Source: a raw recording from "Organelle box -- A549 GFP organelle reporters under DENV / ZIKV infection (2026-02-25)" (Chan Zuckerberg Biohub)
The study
Live human A549 lung adenocarcinoma cells, each well carrying one GFP-tagged organelle marker, were imaged in 3D every 6 h on a spinning-disk confocal in dengue-infected, Zika-infected and two uninfected control wells.

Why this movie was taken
It is one of 9 fields from dengue well C2 with this marker, part of a systematic collection and not chosen for what it shows. Comparison movies come from Zika well D2 and uninfected wells A2 and B2. Left panel: GFP-tagged MAP1LC3B (autophagosome marker), a maximum projection that may not span the full cell depth, gamma 0.7, bright parts may saturate. Right: label-free phase of the same field, one plane, reconstructed from brightfield. Scale 0.352 µm per pixel. Only 4 frames, at 0, 6, 12 and 18 h after the first; filming began a few hours after virus was added, exact delay and dose not given. No channel reports which cells are infected. Cells can move, divide or detach unseen between frames; bleaching, drift and focus are uncorrected. Fields of one well may overlap and are not independent replicates.

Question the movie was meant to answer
In a dengue-exposed well, do the GFP-MAP1LC3B signal and the cells' appearance in phase change over 18 h, and if so how, compared with uninfected and Zika wells?

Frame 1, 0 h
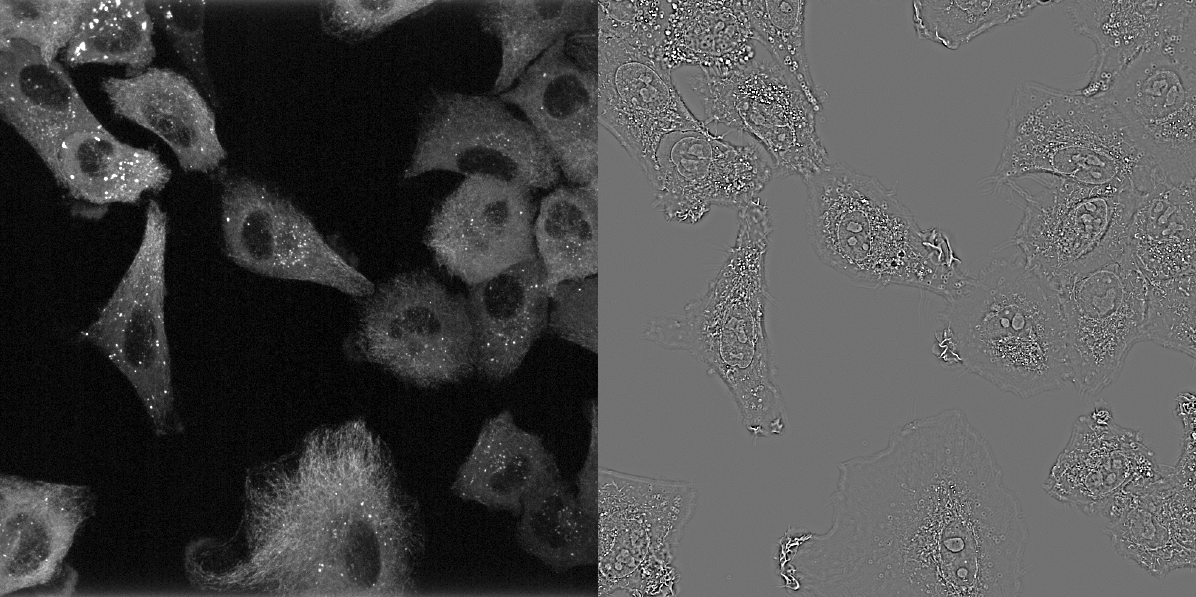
These A549 cells are running ordinary, uneven autophagy, with no damage yet that can be pinned on virus. Each carries GFP-MAP1LC3B, which exists as a soluble cytosolic pool until it is conjugated to phosphatidylethanolamine on a growing autophagosome membrane, where it concentrates into a spot. The autophagosome then fuses with lysosomes and its cargo is degraded, so spot number reflects both formation and clearance and cannot alone report flux.

Most of the reporter is still diffuse in the cytoplasm, leaving the nuclei darker, and most cells add small puncta, often clustered beside the nucleus as in the tapered central cell. Two neighbouring cells hold much larger, brighter bodies: probably enlarged or clustered autophagic compartments, though reporter aggregates are possible. The broadly spread cell shows fine filaments radiating to its edge, consistent with LC3's known microtubule association.

In phase, most cells are attached and spread, with clear nucleoli, granular perinuclear cytoplasm and thin lamellae; some carry crumpled, ruffle-like edges or tails. One of the two cells with bright bodies, at the top of the upper-left group, already has coarse rounded beads along its margin. Uninfected cells at this time can have similar beaded margins, so this alone does not mean infection.

In other work dengue increases LC3 puncta in A549 cells and later appears to slow autophagic clearance (PMC8540618). The movie asks whether puncta or cell shape shift over 18 h. Because infected cells are unmarked and cells already differ, these bright bodies cannot be attributed to dengue.

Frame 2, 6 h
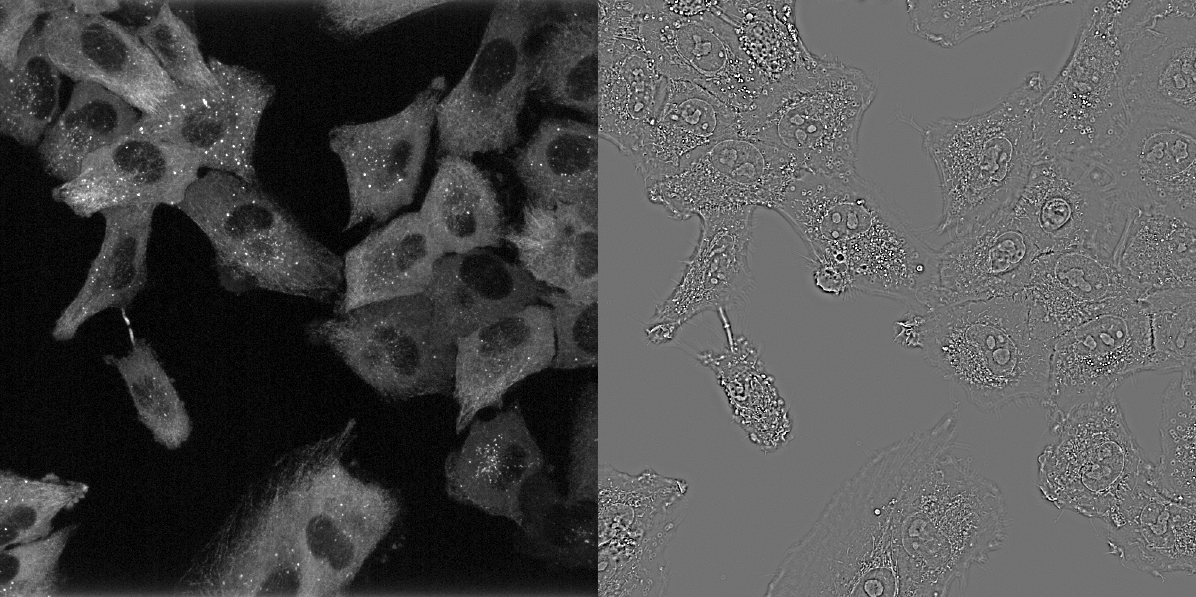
These A549 cells keep proliferating, migrating and running autophagy, with no widespread damage. The elongated cell beside the upper-left group has probably divided: two cells with separate nuclei now lie near its place, their combined area close to that of the earlier cell, joined by a thin bridge also seen in phase. GFP-MAP1LC3B is bright in two bridge segments, each about 3 to 5 µm long, and phase shows a compact body in the narrow gap between them. That is the layout of a late cytokinetic bridge, where microtubules bundle on either side of a dense midbody, so this signal probably reflects LC3 on microtubules rather than autophagosomes. An uninfected well shows a similar LC3-bright bridge, so it is not a viral effect. The lower presumed sister is still compact, with small beads along its edge, as recently divided cells often have while they respread. Both sisters carry fewer puncta for their area than the elongated cell did.

The tapered cell keeps its puncta clustered beside the nucleus, consistent with autophagosomes gathering near the microtubule-organising centre. The largest bright bodies in the upper-left cells are gone or much reduced, and a cell there now has scattered, mostly smaller spots. Clearance, dispersal, division or cell movement could explain this; six-hour gaps prevent secure tracking. Puncta still vary widely between neighbours and are, if anything, slightly sparser across the field than at 0 h.

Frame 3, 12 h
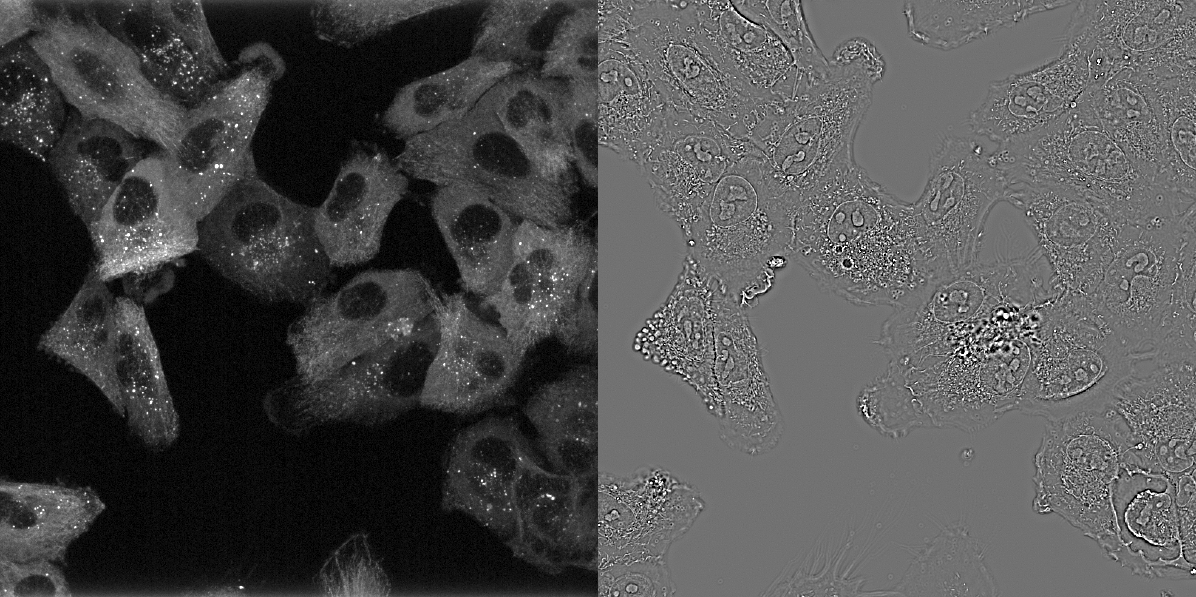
The bridged pair has probably completed abscission and settled back into interphase: two flattened cells now lie side by side near its place, and the bright LC3-decorated bridge is gone. The cut itself fell between frames. Both cells of the pair now carry more GFP-MAP1LC3B puncta than either bridged cell did at 6 h, most of all the more elongated one, although which sister is which is not certain. The other cell is lined with small rounded beads on its free edge, probably surface blebs.

Several cells also show more or brighter puncta, including the bright-edged cell just above the pair and cells in the upper-left group. There, autophagosomes are either forming faster or being cleared more slowly. Two of the upper-left cells show many puncta against a dim cytosol. The central cell is different: its cluster beside the nucleus is no larger than before and stands out because the diffuse reporter around it has dimmed. Neighbours in the upper right remain mostly diffuse, so the change is patchy. It would fit asynchronous infection, but also ordinary variation, nutrient depletion or cells entering the field.

In the lower-right group a large clear space, empty of reporter, now curves around a rounded cell body with its own nucleus and a few bright LC3 bodies. It could be a giant vacuole, or a gap left as that cell retracts from or is engulfed by its neighbours. Coarse dark granules also cluster between nuclei in the central-right group, partly near LC3 puncta; they could be vacuoles, lipid droplets or engulfed debris. Most cells stay spread with intact nuclei, so there is no widespread cytopathic effect. The broad cell has largely left, leaving thin lamellae at the field's edge.

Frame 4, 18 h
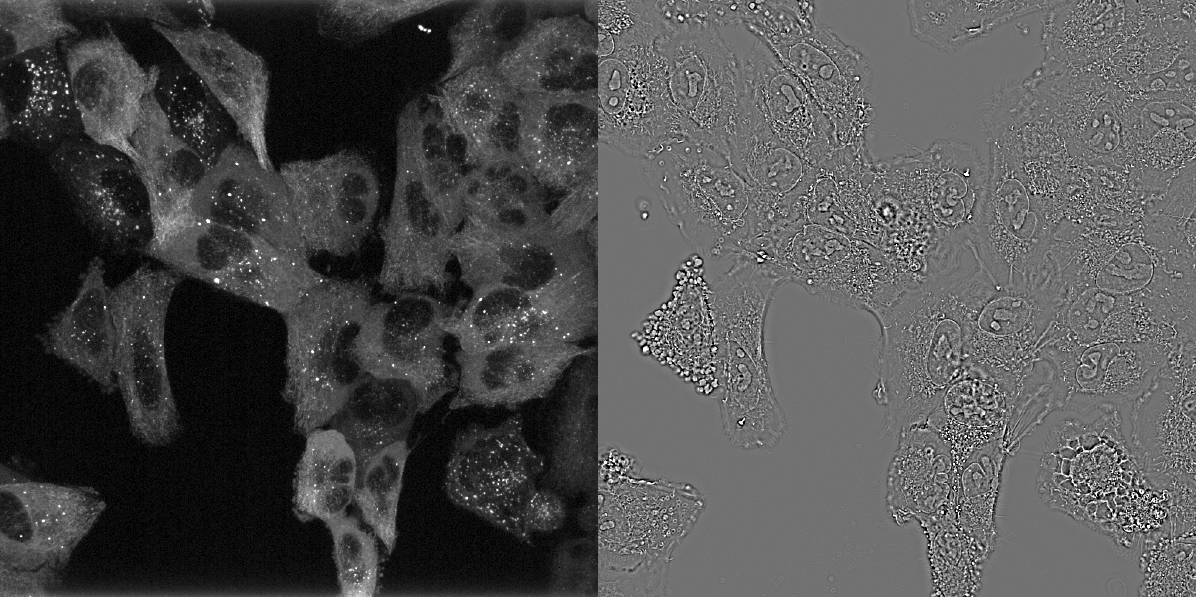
By 18 h a minority of cells look stressed, while their neighbours keep migrating and closing gaps. Beads about 1 to 2 µm across now crowd most of the margin of one cell of the presumed sister pair, where at 12 h they lined mainly one edge. They project from the cell and contain weak, diffuse GFP-MAP1LC3B without a bright rim, so they are probably surface blebs filled with cytoplasm rather than vacuoles or autophagosomes. Similar beads occur on uninfected cells, though here they spread while the cell shrank a little. Both cells of the pair have lost many of their 12 h puncta, so that autophagic rise was transient.

A lower-right cell, next to the clear space of 12 h, has changed differently. Large clear compartments that exclude the reporter ring its nuclear region like a honeycomb, so these are probably vacuoles, and its puncta have multiplied several-fold and scattered through the cell. A small, rounded, granular body with its own puncta sits against it, perhaps what remains of the enclosed neighbour. Swollen ER or endosomes could form such vacuoles; LC3 does not coat them.

The upper-left cells with bright puncta and dim cytosol persist, and the cytosol there is dimmer than at 12 h. Greater lipidation, blocked clearance, falling expression or replacement by other cells could explain this.

Across the field, puncta remain about as dense as at 0 h, whereas they became sparser by 18 h in the uninfected fields compared. That would fit induced or slowed autophagy in the dengue well, but one well and unmarked cells cannot establish it.

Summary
These A549 cells run basal autophagy. Soluble GFP-MAP1LC3B becomes lipidated onto autophagosome membranes and appears as puncta, which disappear as autophagosomes fuse with lysosomes and are degraded, so their number balances formation against clearance. At 0 h most cells combined diffuse reporter with some puncta, two held large bright bodies, and one of those already had a beaded margin. By 6 h the bodies had gone or shrunk, and an elongated cell had probably divided, leaving two cells joined by an LC3-bright bridge. By 12 h the bridge was gone, both presumed sisters and several upper-left cells carried more puncta, and a large clear space had opened around a rounded lower-right cell. By 18 h both sisters had lost many of their puncta, and blebs crowded the margin of one, having lined one edge at 12 h. A lower-right cell had filled with clear vacuole-like compartments and many puncta. Some upper-left cells showed bright puncta against a cytosol that dimmed from 12 to 18 h. Meanwhile the neighbours stayed spread, kept moving and closed gaps, so autophagy and stress varied from cell to cell.

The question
Partly. In this field, puncta per cell area dip at 6 h and return to about their starting level, with large changes only in some cells. A second dengue field also holds roughly steady, and the one Zika field examined rises from a lower start. In all three uninfected fields examined, from both wells, the density falls by about a third to two thirds over 18 h. The difference is therefore mainly that puncta persist in the virus wells, not that they surge. Crowding does not easily explain it, because the fall also occurs in a sparse uninfected field and not in the crowded Zika field. In phase, beaded margins also occur in uninfected cells, so they are not specific to infection. Large clear compartments appear in this field by 12 to 18 h and in several Zika cells at 18 h, and were not evident in the three uninfected fields. There is no widespread rounding or detachment here. Attribution to dengue remains tentative: there is one well per virus, fields are not replicates, infected cells are unmarked, and cells come and go. In other work dengue raises LC3 puncta in A549 cells and seems to slow clearance at 36 to 48 h (PMC8540618), but puncta without a lysosomal block cannot separate induction from slowed clearance.

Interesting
1. Two cells become vesicular in different ways. The presumed sister's beads contain weak diffuse reporter, so they are probably blebs; the lower-right cell's compartments exclude it, so they are probably vacuoles, and its puncta multiply. Similar clear compartments in Zika cells make a shared viral effect possible; the cause is not shown. Test: membrane, ER, LAMP1 and death dyes, dengue NS3 or E staining, and faster 3D imaging.

2. At 6 h GFP-MAP1LC3B marks two bridge segments flanking a gap, where phase shows a compact body, probably the midbody. An uninfected well has a similar bridge, so this is ordinary division. It probably binds midbody microtubules, though autophagic membrane is possible; I am confident of the bridge, less of the mechanism. Test: tubulin and midbody labels, plus lipidation-deficient G120A LC3, which should remain if microtubules recruit it.

3. Some upper-left cells pair bright puncta with a cytosol that dims from 12 to 18 h. If these are the same cells, conversion of the soluble pool is possible, but falling expression or cell replacement would look similar; confidence is low. Test: continuous tracking with a co-expressed reference protein, bafilomycin, and a tandem RFP-GFP-LC3 flux reporter.

